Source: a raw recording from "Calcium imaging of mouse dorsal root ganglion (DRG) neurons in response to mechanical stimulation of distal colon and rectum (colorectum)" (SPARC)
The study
The authors image dorsal root ganglia (DRG, T12 to S1) still connected to the mouse colorectum ex vivo, stimulate the colorectum mechanically (distension, mucosal shear) and then chemically, and map which sensory neurons respond and in which ganglia.

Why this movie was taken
It is one of many routine recordings, not chosen for what it shows, and may be uneventful. It shows the L5 DRG of mouse 20200515 (male, 23.8 weeks, saline group). The stimulus, read from the file name, is fluid flow along the colorectal lining (mucosal shear); onset times are not recorded. VGLUT2 sensory neurons express GCaMP6f (brighter when calcium rises); only a small share serve the colon. Top: widefield fluorescence, reduced in size. Bottom: same field, aligned, each spot's rise over baseline relative to its surroundings (black none, white 4%), lightly smoothed. It hides field-wide changes; focus shifts, movement or debris can light it up, and rings or crescents are probably dust. 175 frames, 0 to 34.8 s, one in 12 of 2100 kept, so brief events can be missed. Scale not recorded; the record's frame rate does not fit this file.

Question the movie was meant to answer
Do any neurons in this ganglion change calcium during mucosal shear, and if so, where and when?

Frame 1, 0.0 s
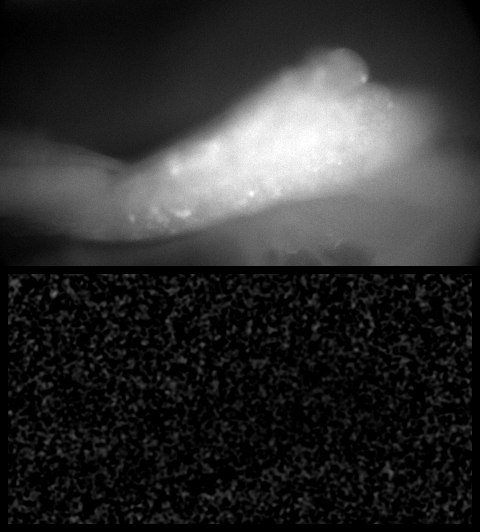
The L5 ganglion holds the cell bodies of sensory neurons, each with one axon that splits, one branch running out to the body and the other into the spinal cord. Here the ganglion is the bright swelling, tapering into a paler bundle of nerve or root; the frame does not say which. Most L5 neurons are known to serve the hindlimb and skin, so few, if any, should reach the colon.

Fluid shear over the colorectal lining should deform endings in or near the mucosa and open mechanically gated channels. If spikes follow, they travel up the axon and can invade the cell body, where voltage-gated calcium channels open and calcium binds GCaMP6f. A responding neuron should therefore appear as a soma-sized spot that brightens quickly and fades more slowly as calcium is cleared.

For now the ganglion looks quiet. The VGLUT2 neurons glow diffusely, with discrete bright somata along one margin and near the tapered end. Their steady brightness could reflect high GCaMP6f expression, raised resting calcium, poor health or a superficial position, and is not evidence of firing. The rise-over-baseline map shows only fine speckle, as much off the ganglion as on it, so no neuron stands out yet.

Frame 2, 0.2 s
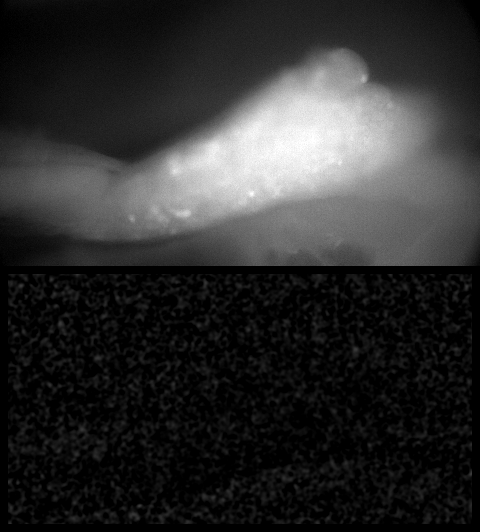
One VGLUT2 neuron at the base of the small blunt-end lobe may already be carrying a little calcium, while the rest of the ganglion stays quiet. A soma-sized patch there stands about 0.5% over baseline, when other spots on the ganglion rarely flicker above about 0.3%. GCaMP6f brightens within about a tenth of a second of spikes in other neurons, so a spike just before or during this interval could produce it.

The patch lies near a bright edge, where slight movement could mimic firing, but a companion recording of this ganglion shows strong calcium rises in the same place, so an active soma does lie there. One more step in place would make a real transient more likely. The bright somata along the margin and near the tapered end hold their brightness, and the weak haze over the paler bundle and beside the ganglion is too broad to be single neurons firing.

Nothing seen so far says that shear has started, so this could be spontaneous activity.

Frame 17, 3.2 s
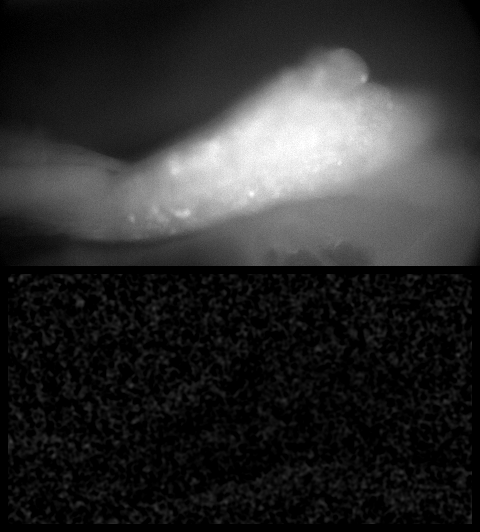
The neuron at the base of the blunt-end lobe goes through a small calcium transient and recovers, probably after one spike or a few. Its GCaMP6f signal grows in place to about 0.8% over baseline at 0.8 s, is still near 0.5% at 1.4 s and is lost in the flicker by about 2 s. In DRG somata of this same kind of preparation GCaMP6f returns to baseline within 1 to 2 s of a spike (PMC6513768), so the decay suits brief firing. That work usually found more than 3% per spike, so this soma may be out of focus or diluted by widefield glow from its neighbours.

Movement of the nearby bright edge is a poor explanation, because the tissue is nearly still and the patch is compact and rises and falls in one place. Elsewhere the ganglion stays quiet to 3.2 s. The most distinct speck then lies off the ganglion, where there is no soma to respond, and the weak band along the ganglion's upper margin follows an edge rather than cells.

Nothing marks the start of shear yet, so this looks like ongoing or spontaneous activity.

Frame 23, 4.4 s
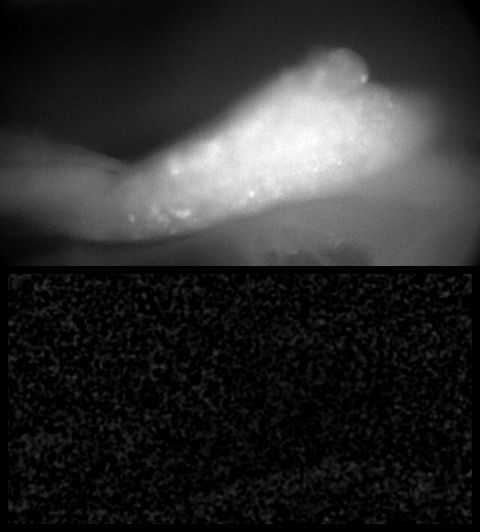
The ganglion stays silent from 3.2 to 4.4 s: no VGLUT2 soma brightens and holds that brightness from one kept frame to the next, and the bright cells along the margin and near the tapered end look unchanged.

The weak band along the ganglion's upper margin was clearest at 3.4 s and had faded by about 3.8 s. It ran along a stretch of edge without resolving into cell bodies, so a slight shift of the tissue is a better explanation than several neurons firing together. The diffuse haze over the paler bundle persists. Axons there could carry GCaMP6f and spikes, but conducted activity should follow fibres, and this haze shows no track and no partner soma.

If shear is already flowing, it is not driving any visible L5 neuron hard enough to detect. That would fit the sparse colonic supply expected here, but an unstimulated baseline would look the same.

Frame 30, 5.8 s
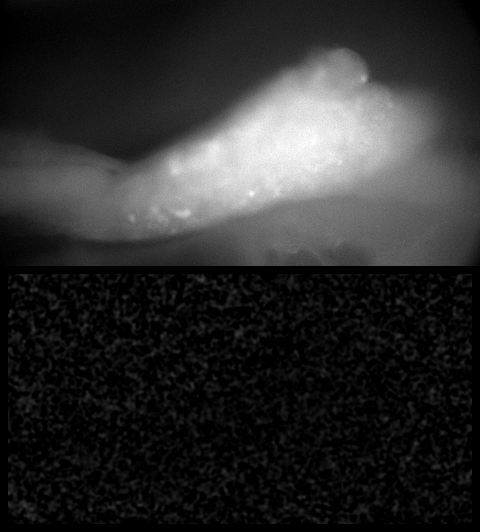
The L5 ganglion remains silent through 5.8 s, with no VGLUT2 soma showing a calcium rise that holds across neighbouring frames, but the stimulus has probably just begun. Between 5.6 and 5.8 s the whole field dims abruptly by a few percent, including the empty bath, so this is a change of light and not of calcium. The second shear recording of this ganglion dims at the same time, and the two distension recordings dim four times for 4.2 to 5 s each, much like the four 5-s pressure steps used in this preparation (PMC6513768). The dimming therefore probably marks flow starting at about 5.7 s, although nothing here shows the flow itself.

Over the paler bundle the haze narrows to a faint streak around 5.2 to 5.4 s, then sinks into the speckle by 5.8 s, along with the haze beside the ganglion. A volley in axons carrying GCaMP6f could in principle give a streak along fibres, but no soma brightens with it. A shared decline in two separate regions fits the change of light or slight movement better than firing.

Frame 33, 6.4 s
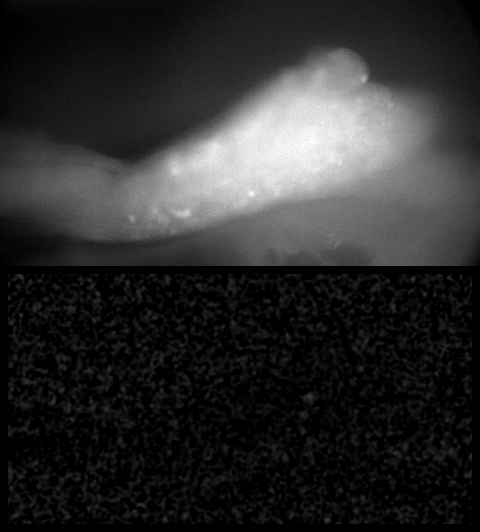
One VGLUT2 neuron inside the ganglion starts a small calcium rise within about half a second of the probable start of flow. A soma-sized patch in the bright middle of the ganglion, toward the blunt end, is absent at 5.8 s, barely detectable at 6.0 s, then clear in the same place at 6.2 and 6.4 s, at about 0.7% over baseline. A fainter patch nearby could be a second cell, scattered light or noise.

The patch lies away from the edges where movement could mislead, and a companion recording of this ganglion shows calcium rises of about 2% in the same place, so an active soma does lie there. A buried soma's signal would be diluted by glow from its neighbours, so a small rise need not mean weak firing. If spikes are loading this cell with calcium, the patch should grow or decay gradually in place.

The bright marginal somata stay steady. The timing suits an afferent catching the first movement of fluid, but one small event cannot separate that from a chance spike, and the change of light at 5.8 s could add slightly to such a faint rise.

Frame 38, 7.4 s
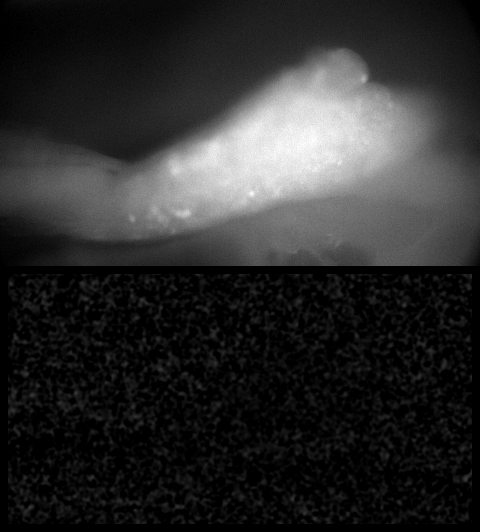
The VGLUT2 neuron in the middle of the ganglion has returned to baseline, so its firing was brief. Its patch fades in place from 6.4 s and is at the level of the flicker by about 7.0 s. Counting from its first trace at 6.0 s, the signal lasted about a second. That suits a single spike or short burst, since GCaMP6f in DRG somata of this preparation usually recovers within 1 to 2 s of a spike (PMC6513768) as calcium is pumped out or buffered. The quick rise and slower fade in one place favour a small transient over a shift of the tissue, which is nearly still.

The fainter neighbouring patch is also gone, and no other soma takes over. If flow did begin near 5.7 s, this cell is not being driven steadily: a sustained response would probably show repeated or prolonged firing. A rapidly adapting ending and a lone spontaneous discharge would look the same. Weak haze over the paler bundle is again too diffuse to trace to fibres.

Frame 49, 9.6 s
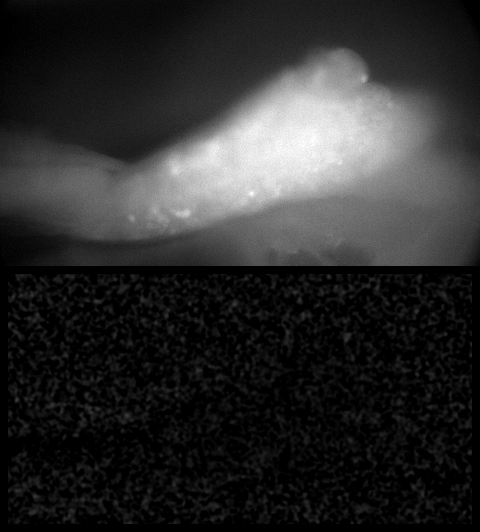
A VGLUT2 neuron in the small lobe at the blunt end begins to load with calcium at the very end of this interval, after two quiet seconds. A soma-sized patch inside the lobe is within the flicker at 9.2 s, just visible at 9.4 s, and about 0.6% over baseline at 9.6 s, roughly twice what other spots on the ganglion reach by chance. It is not the lobe-base cell that brightened in the first second, which stays quiet here. A weak streak appears with it along the nearby upper margin, so persistence in place is still needed to be sure of firing.

Until then the ganglion is essentially silent from 7.4 s. The neuron in its middle does not fire again visibly, and the somata along the margin and near the tapered end hold their GCaMP6f brightness. If flow began near 5.7 s, the lobe cell answers almost four seconds late, which would need fluid to take time to reach its endings or to build up shear; a spontaneous bout needs no such delay.

The haze near the paler bundle gathers into a weak band by its upper edge from about 8.8 s. It resolves no fibre, and movement or uneven light explains it better than axonal activity.

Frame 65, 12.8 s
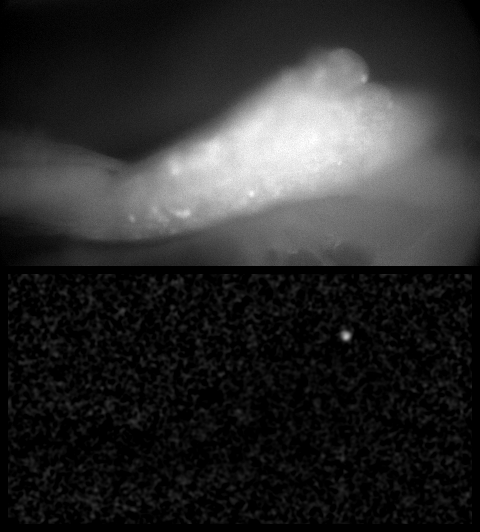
The VGLUT2 neuron in the small lobe at the ganglion's blunt end loads heavily with calcium, the strongest response so far. The soma brightens in place to roughly 3% over baseline by 12.6 to 12.8 s, where it levels off. The climb is a staircase: one step to about 1% by 10.0 s, a second to about 1.7% by 10.8 s, and a third from 11.6 s to the peak. The margin streak fades meanwhile, and other somata stay steady, so a focus shift or drifting debris is unlikely.

In DRG somata of this preparation GCaMP6f recovers within 1 to 2 s of a single spike, and transients add up once spikes come faster than about one every two seconds (PMC6513768). A stepped climb lasting about three seconds therefore implies continuing calcium entry, probably a slow train of spikes or small bursts, each opening voltage-gated channels before the previous calcium is cleared. Slow release from stores or a leak in a damaged cell could also ramp, but would be less likely to rise in steps.

The flow was probably running by then, so its endings may be depolarised by shear. In that earlier work, though, the few L5 colonic afferents responded to strong distension and none to shear (PMC6513768), so spontaneous firing remains a serious alternative.

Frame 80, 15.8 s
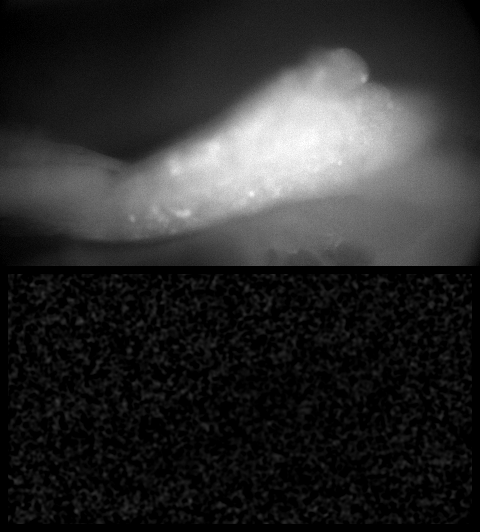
The VGLUT2 neuron in the blunt-end lobe has stopped gaining calcium and is clearing its load. Its GCaMP6f signal is still near peak at 13.2 s and fades in place to a little over half by 14.2 s. It then pauses near 1.5% over baseline, with a slight rise at 14.6 s, before falling to about 1% at 15.2 s and to the edge of the flicker by 15.8 s. The pause suggests that an occasional spike still topped up the load while firing slowed and membrane pumps, the ER and mitochondria outpaced calcium entry. GCaMP6f in these somata usually recovers within 1 to 2 s of a spike, so a decline of about three seconds fits a tapering discharge or slow clearance of a heavy load.

Near-complete recovery makes a lasting leak in a damaged cell unlikely. The whole transient, roughly six seconds of rise and fall, fits one bout of firing. The light over the field has not changed back, so if the dimming marks the flow, the bout ended while shear continued. Adapting endings or a spontaneous bout would look the same. No other soma joins in, so the activity remains confined to one visible cell.

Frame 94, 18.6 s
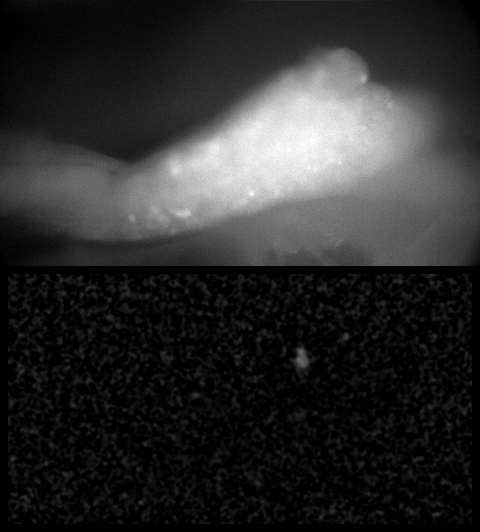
Two neighbouring VGLUT2 neurons are now loading with calcium just inside the ganglion's margin, between the blunt-end lobe and the bright middle. The patch is about twice as long as the lobe cell and its two ends behave separately: the end farther from the margin appears at about 17.4 s and is near 1.2% by 18.0 s, while the nearer end only starts to rise around 18.0 s and reaches about 1% at 18.6 s. A lag of that size suits two touching somata better than one large or blurred cell.

The lobe soma that fired before starts another bout at about 16.4 s, reaches about 1.6% over baseline at 17.6 s and has fallen to roughly half by 18.6 s. This smaller, shorter transient suggests fewer spikes, and its return shows the previous decline was not lasting adaptation. One cell fades as the others climb while edges stay quiet, so movement is unlikely. Endings in different places meeting the flow at different moments could explain the stagger, but so could spontaneous firing.

A faint, compact patch of about 0.4% also persists deeper in the ganglion's bright middle from 16.2 to 18.0 s. It could be a weakly active soma below the focal plane, but is too small to count.

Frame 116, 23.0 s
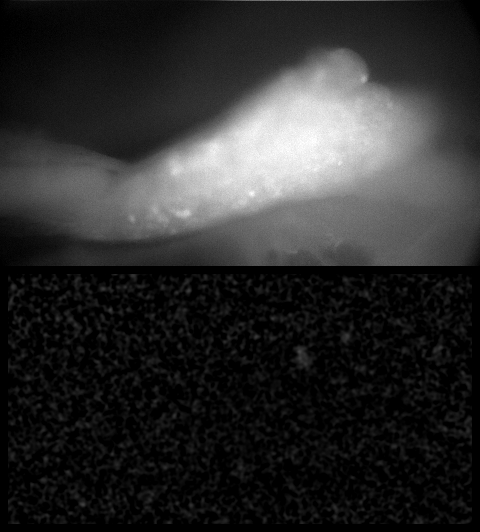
The two neighbouring VGLUT2 neurons have passed their peaks and are slowly clearing calcium. The soma farther from the margin peaks near 1.5% over baseline at 18.8 s, and the one beside the margin near 1.9% at 19.8 s, about a second later. Both then fade in place and are still detectable at 23.0 s. Decay over more than three seconds is longer than the 1 to 2 s usual after a spike in these somata (PMC6513768), so sparse spikes probably continue. That they are separate cells is supported by a distension recording of this ganglion, in which only the soma farther from the margin brightens.

The lobe soma falls to baseline by about 20.0 s, then rises again from 21.8 s to about 0.9% at 22.6 s, a third and smaller bout. Each of its bouts is weaker than the last, which could reflect adaptation of its endings during continued flow or a waning spontaneous discharge.

The bright somata along the margins and near the tapered end show no transient. One soma on the margin opposite the active cells carries a steady trace of about 0.4% from about 20 s, so faint that a minute shift of this bright cell could produce it.

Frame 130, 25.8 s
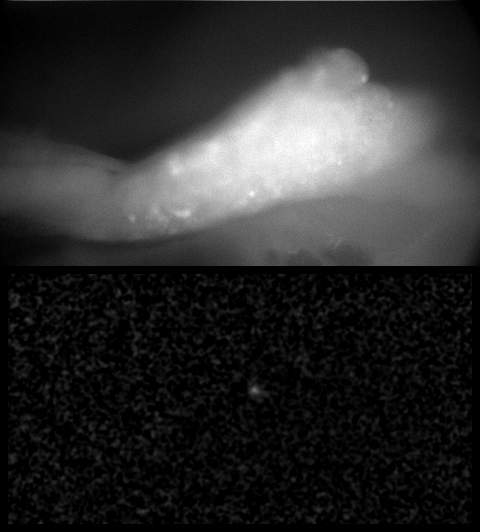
Another VGLUT2 neuron is now loading with calcium, about midway along the ganglion and toward the tapered end from the earlier responders, a short way in from the same margin. It coincides with one of the brighter somata there. Its GCaMP6f signal emerges from the flicker at about 23.4 s, strengthens in place and levels off at 1.5 to 2% over baseline from about 25.2 to 25.8 s. As in the lobe cell, a climb over about two seconds implies repeated calcium entry, probably a spike train rather than one spike. Its compact core suggests a single soma near the focal plane.

The neighbouring pair keeps clearing its load. The soma beside the margin is almost at baseline by 24.4 s, while the other brightens slightly again, to about 0.6%, from 24.6 to 25.4 s, perhaps with another spike or two. The lobe soma's third bout fades more slowly than it rose, is still near 0.5% at 23.4 s and flickers at that level until about 25.0 s.

Activity has appeared in separate somata in turn, which would fit flow reaching different endings at different times, but also independent spontaneous firing.

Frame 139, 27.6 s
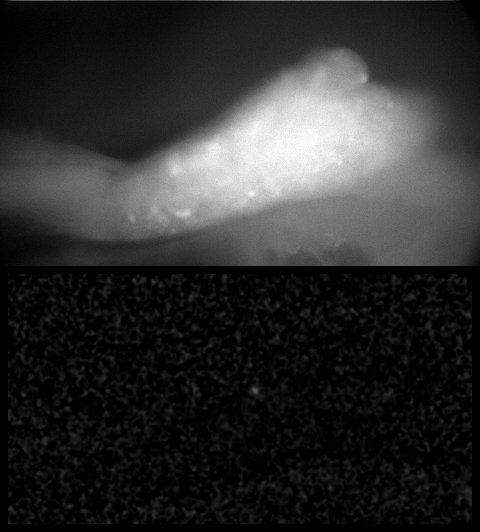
The mid-length VGLUT2 neuron has passed its peak and is clearing calcium, though it is not yet back at baseline. Its GCaMP6f signal falls from its peak at about 25.6 s to some three quarters of it by 26.2 s, then holds that level to 27.6 s, with a slight rise near 27.4 s. A steady plateau more than a second long outlasts the decay expected after a single spike, so sparse firing is probably still topping up the load against pumps and buffering.

Between 27.2 and 27.6 s the whole field brightens back to its earlier level, which probably marks the end of flow. If so, this neuron carries calcium to the last moment of shear, while the others had already stopped: the pair leaves only a trace, and the lobe soma is silent from about 25.2 s. Neither the tapered-end somata nor the axons in the paler bundle show a rise, and no new neuron takes over.

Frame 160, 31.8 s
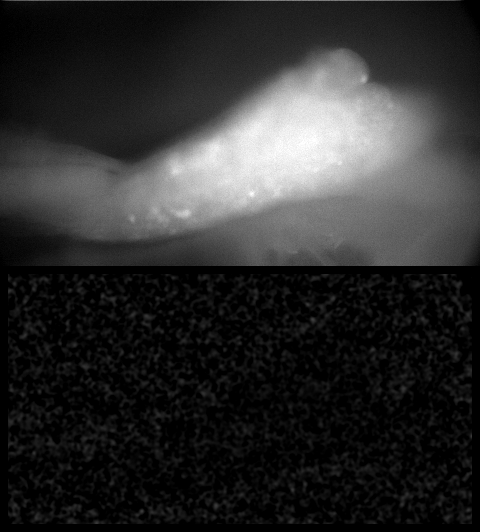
The mid-length VGLUT2 neuron finishes clearing its calcium load, and the ganglion is quiet again. Its GCaMP6f signal drops to about half its peak by 28.0 s, lingers near 0.6% over baseline until 29.8 s and is lost in the speckle by about 31 s, with no rebound. From first trace at about 23.4 s the whole transient lasted roughly seven seconds, the longest single rise and fall seen here. Full recovery in place favours a bout of firing that ended over injury or lasting calcium leak.

The drop follows within half a second of the field's return to full brightness, which would suit firing that slows when flow stops, but the light change itself could nudge so small a signal. No other soma takes over, and the lobe cell and the pair stay silent. A quiet spell after the probable end of flow is what a shear-driven response predicts, yet a few seconds is too short to exclude a gap between spontaneous bouts.

Haze strengthens over the paler bundle around 28.4 to 29.0 s without resolving fibres, so it remains poor evidence for axonal firing. A faint patch by the margin beside the lobe at 31.8 s barely exceeds the flicker and lies near an edge. A faint brightening near the blunt tip from about 31 s is broader than a soma.

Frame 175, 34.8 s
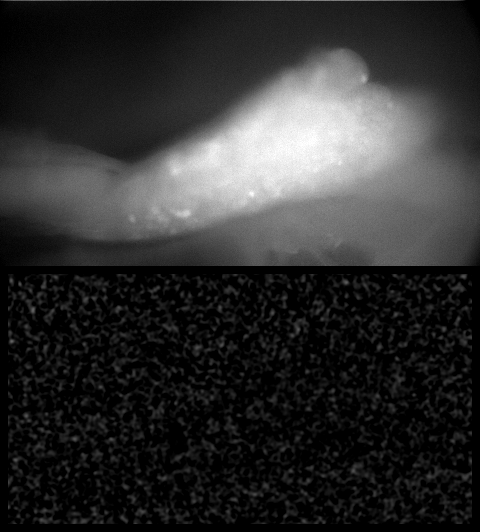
The L5 ganglion ends the recording quiet. The lobe cell, the pair and the mid-length VGLUT2 neuron all stay at baseline, and the margin patch seen at 31.8 s does not persist, so it was probably noise or movement. A faint brightening near the blunt tip, about 0.3%, lasts from about 31 to 34 s. It is broader than the active somata and has no sharp core, so it could be a deep neuron out of focus or a small change of focus, and I do not count it. The coarser speckle at 34.8 s spreads on and off the ganglion alike, so it is noise, not activity.

Taken together, four neurons clearly changed calcium: the lobe cell from about 9.4 s and again from 16.4 and 21.8 s, the two touching cells from 17.4 and 18.0 s, and the mid-length cell from 23.4 s. Two others gave small transients, at the lobe base near 0.8 s and in the middle near 6.2 s. All but the first began between 5.7 and 27.4 s, while flow was probably on. That would suit a few shear-sensitive afferents, but the lobe-base cell fired before any stimulus, so spontaneous firing cannot be excluded.

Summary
The L5 ganglion houses sensory cell bodies whose axons link body tissues to the spinal cord. Shear on the colorectal lining should depolarise colonic endings; spikes reaching the soma open calcium channels, and GCaMP6f in VGLUT2 neurons reports the entry. A neuron at the base of the blunt-end lobe gave a small transient at about 0.8 s, and one in the ganglion's middle another at 6.2 s. A neuron in the lobe then loaded calcium in steps from about 9.4 s, reached roughly 3% near 12.6 s and was nearly recovered by 15.8 s. It fired again, more weakly each time, from 16.4 s and from 21.8 s. Two touching neurons beside it rose from 17.4 and 18.0 s, peaked about a second apart near 19 and 20 s, and had largely cleared by about 26 s. A fourth soma, midway along the same margin, was active from about 23.4 to 30.6 s. Each recovered in place, so these were probably bouts of firing rather than injury. The other bright marginal somata showed no clear transient, and the ganglion ended quiet.

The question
This movie answers it partly. Calcium clearly rose in four neurons: the lobe cell (12.8 s is clearest), the touching pair (18.6 to 23.0 s) and the mid-length cell (25.8 s). Two more gave small transients. Persistence in fixed soma-sized spots, in tissue that hardly moves, makes movement unlikely.

When shear acted can be inferred. The whole field dims at about 5.7 s and recovers at about 27.4 s. The other shear recording of this ganglion does the same, and the distension recordings dim four times, much like the four 5-s pressure steps of this preparation (PMC6513768). Flow probably ran between those times, and every rise except the first began within them.

Whether shear caused the rises is still open. No colonic label identifies these cells, and the lobe-base cell fired before the dimming. In a distension recording of the same view, strong transients of 2 to 3% also came before the first step. In earlier work only 0.9% of recorded colorectal afferents lay in L5, and all seven were high-threshold distension cells (PMC6513768). In favour of shear, the lobe cell, the marginal cell of the pair and the mid-length cell stayed silent in that distension recording, as mucosal afferents should. Weak, deep or brief activity may also have been missed, so the count is a minimum.

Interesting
The lobe cell climbed in steps over about three seconds, and its later bouts shrank. Spike transients in these somata add up above about 0.5 Hz (PMC6513768), so the steps could be a slow spike train, and the decline adaptation; release from stores is an alternative. I am fairly sure of the shapes, less of the cause. The dimmings in the distension recordings last 4.2 to 5 s, so if they are the 5-s steps the movie's clock is roughly right. Simultaneous soma recording, or emptying stores with thapsigargin, would separate these.

The active somata peaked in turn rather than together. Flow might reach separate receptive fields at different moments, or the cells might fire spontaneously. The order is clear, but its meaning is a guess. Repeated, time-stamped shear trials with no-flow controls, then local probing of the mucosa, would test it.

The two touching somata rose almost a second apart. They may share an input or be coupled through satellite glia, as gap-junction coupling among these glia increases after colonic inflammation (PMC4602093). This was a saline mouse, however, and in the distension recording only one of the pair brightened, so tight coupling is unlikely. Confidence is moderate that they are two cells and low for any coupling. Confocal or two-photon imaging would resolve the cells, and a gap-junction blocker would test coupling.

